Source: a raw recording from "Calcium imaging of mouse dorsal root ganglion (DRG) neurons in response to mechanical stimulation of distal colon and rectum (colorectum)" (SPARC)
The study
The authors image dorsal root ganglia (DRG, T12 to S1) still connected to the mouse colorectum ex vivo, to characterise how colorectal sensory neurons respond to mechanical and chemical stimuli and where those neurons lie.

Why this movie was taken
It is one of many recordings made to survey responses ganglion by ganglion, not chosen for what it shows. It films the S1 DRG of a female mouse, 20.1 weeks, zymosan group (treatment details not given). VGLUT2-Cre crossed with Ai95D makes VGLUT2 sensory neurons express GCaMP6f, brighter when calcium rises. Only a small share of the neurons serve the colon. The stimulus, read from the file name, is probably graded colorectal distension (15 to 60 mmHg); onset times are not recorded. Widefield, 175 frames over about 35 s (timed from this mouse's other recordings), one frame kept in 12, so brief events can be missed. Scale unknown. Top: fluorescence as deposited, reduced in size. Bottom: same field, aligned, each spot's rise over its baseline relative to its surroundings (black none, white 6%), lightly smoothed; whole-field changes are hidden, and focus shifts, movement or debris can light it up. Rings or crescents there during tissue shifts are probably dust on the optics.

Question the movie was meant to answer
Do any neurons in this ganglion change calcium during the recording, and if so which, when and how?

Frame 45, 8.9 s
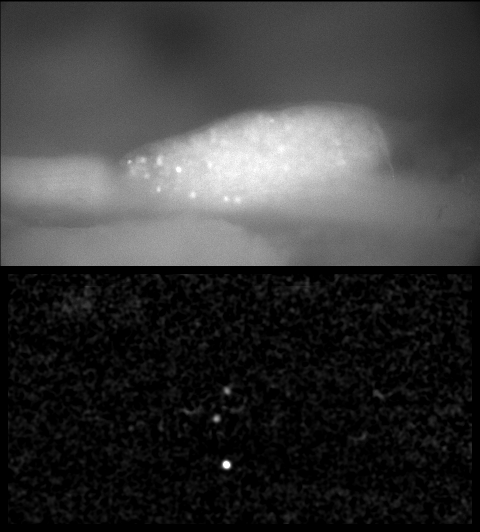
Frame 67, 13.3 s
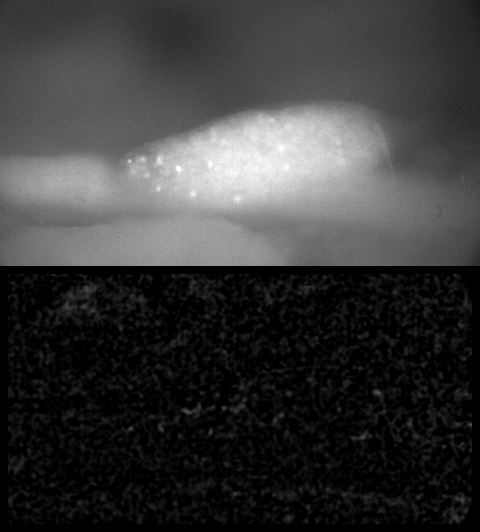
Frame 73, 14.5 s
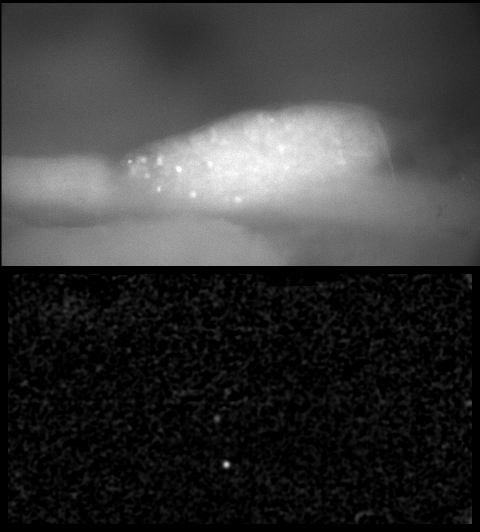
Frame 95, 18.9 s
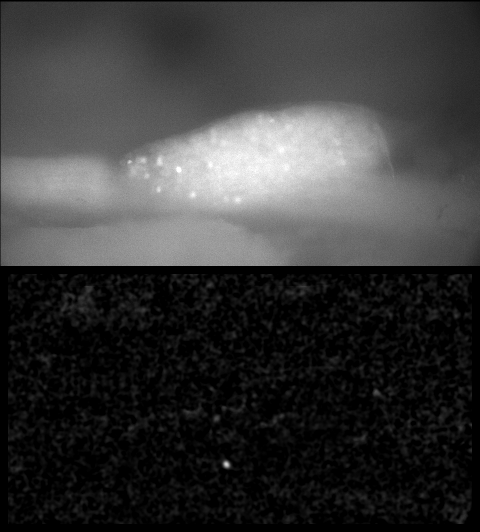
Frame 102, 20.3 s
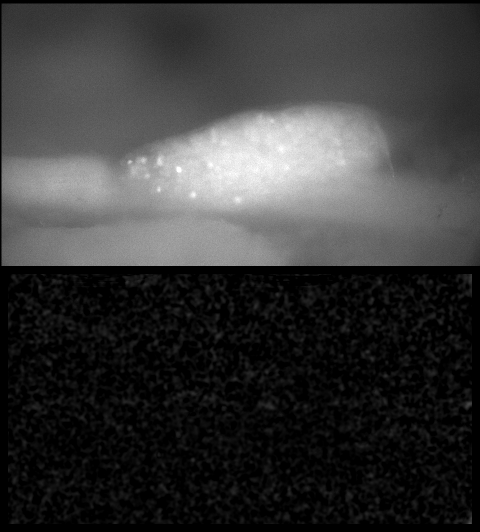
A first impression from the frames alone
The strongest responder holds its calcium for less time as the pull on the ganglion grows. Frames: the neuron brightens at the start of all four displacements, but begins to dim about 4, 3, 3 and 1 s into them. In the last two it nears baseline while the ganglion is still displaced (weak at 23.9 s, absent as a strong spot by 29.0 s). Established knowledge: stretch-sensitive colorectal afferents usually give more spikes at higher distension, although many adapt. Inference: a stimulus-response curve in which duration shrinks with load would be unusual. It could reflect faster adaptation of the ending, spike failure (conduction or depolarisation block) at high drive, cumulative fatigue across steps, or colonic muscle relaxing or leaking so that wall tension falls while the tissue stays displaced. Load and order are confounded because the steps only grow.

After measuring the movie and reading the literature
Gut neuron's response shortens over a pressure series
In one recording, one sensory neuron wired to the mouse bowel began each of four growing 5-second gut stimuli with a similar calcium rise but held it for about 4 seconds at the first and 1.4 at the last; in another recording it answered mainly the first, weakest step, so the duration does not track load in a graded way and the cause is untested.

First what cannot be tested: load and order rise together, pressure was not logged and spikes were not recorded. The claim rests on one neuron in one mouse, and graded shortening appears in one of its two distension runs.

In the main movie the finding is real. The ganglion is displaced in four growing plateaus of about 5 s; the published protocol uses 15, 30, 45 and 60 mmHg, and assigning those values here is an inference. At each step the soma brightens within a few tenths of a second. Peak falls modestly (14.0, 13.0, 11.3, 10.7% dF/F, noise 0.42%). Area in the first 1.2 s falls by 17-20%, but the remaining in-step area goes 81, 58, 51, 20 and time above a fixed level 4.8, 4.0, 3.4, 1.6 s. Relative widths tie or swap between early steps depending on settings; step 4 is always shortest. By the end of step 4 the cell is within the range of control spots while the tissue is still displaced. Its neighbour stays sharp, so defocus is unlikely. Keeping one frame in 12 could hide single spikes but not create this trend.

In-step falls at steps 2-4 have time constants near 0.9-1.0 s, close to the release decay (0.7-0.8 s), whereas step 1 sags at 3.7 s. I infer that firing stopped rather abruptly in the later steps.

The other distension run contradicts a graded inverse relation to load: 9.5% at step 1, nothing at steps 2 and 3, and 3.0% at step 4. What holds in both runs is that later steps are answered less than the first. In one of two shear recordings the second bout is also much smaller; in the other the cell responds for about 9 s and answers again. History-dependent run-down fits best, at about 52%. Against it, a second neuron does not run down over three steps in that run, and the first partly returns at the highest step. Spike block, favoured slightly by a high initial drive estimate at step 4, remains possible, as do inflow sensing and local wall relaxation.

The source text classifies cells by response at each pressure; I found nothing there on duration against load, though captions of Figs 6B and 7B may show similar traces. The nearest opened result is run-down and adaptation of mouse colonic nerve to repeated distension. What is left is a single-soma case on a scale of seconds, and a caution that ascending series may misstate pressure coding. Descending or random steps with logged pressure would decide.

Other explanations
1) Load-dependent spike failure (depolarisation block, or conduction block as the nerve is pulled). FOR: the fall in steps 2-4 is at about indicator speed with displacement nearly flat; estimated initial drive is slightly highest at step 4 (about 5.5 against 4.7-4.8, read off the plot; the fast displacement jump could bias it); brief response on unloading. AGAINST: in Lyr0 no initial burst at steps 2-3 and a partial return at the highest load. About 18%.
2) The cell follows inflow or filling, which ends sooner at higher pressure. FOR: displacement rise shortens from about 0.5-1 s to 0.2-0.4 s; strong shear answers; release response could be outflow. AGAINST: step 1 response lasts about 4 s, past the displacement plateau; nothing at Lyr0 steps 2-3. About 14%.
3) Local wall relaxation or tension loss at held pressure. FOR: B is weaker or delayed at step 4 in both runs and at main step 3. AGAINST: B sustained in Lyr0 steps 2-3 while A is silent, so no common loss; no later displacement slump. Pressure and tension not measured. About 12%.
4) Focus or movement artefact: neighbour sharpens and the fall happens at constant displacement. About 3%. Focus does shift between steps, so small amplitude differences (the 14.0 to 10.7% peaks) are less secure than within-step falls.

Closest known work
NEAREST: PMC4220011 (opened): mouse colonic nerve adapts to a plateau during 60-s, 80 mmHg distension, and peaks run down over repeats; later repeats fall further without NaV1.9. Same: adaptation and run-down to distension. Differs: multi-unit splanchnic nerve, constant pressure, minutes between repeats. Left as new: only that one identified S1 soma shows shortening of the maintained calcium response over seconds in a rising series.
PMC6513768 (opened): same group, same four 5-s steps, GCaMP6f; Fig. 3B caption shows distension traces. Differs: no duration-pressure relation in the text read; muscular-mucosal cells absent from S1, whereas A answers both.
PMC7991386 (opened): see source field.
PMC4983075 (opened): cat bladder; cites fibres that decrease or plateau at high pressure; history dependence.
PMC13254814 (opened): mouse bladder units; one class plateaus in physiological filling; rare constitutive units inhibited by noxious stimuli.
PMC3791392 (opened): mouse rectal endings fire continuously under maintained stretch, unlike A at steps 3-4.
PMC7712199 (opened in passages): models; nothing on this.
PMC2838514, PMC3025511 (mouse stretch-sensitive and silent afferents): not in the open collection, so an earlier report there is possible.

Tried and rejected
Defocus or drift within a step: neighbour stable. Display clipping: raw traces used. Saturation: works against the effect. Bleaching: about 2% field. Background or dust: 400 control ROIs. Displacement slump: not seen after the step 4 overshoot. Loss common to all neurons: B sustained in Lyr0 steps 2-3 while A is silent. One trial seen at two depths: A differs between the two distension files. 
Against my reading, reported above: Lyr0 pattern, step 4 return, Lyr1 shear, B not running down in Lyr0, tied steps 2-3, the radius-3 25% width. 
Not done: L1 shear movie not analysed; third spot (x227, y125) not followed up. Corrected from my first draft: ordering of relative widths is not the same in every setting, and estimated drive is slightly higher, not lower, before the step 4 stop. Ten literature searches gave no report of duration shrinking with distension in colorectal neurons; titles and abstracts only.

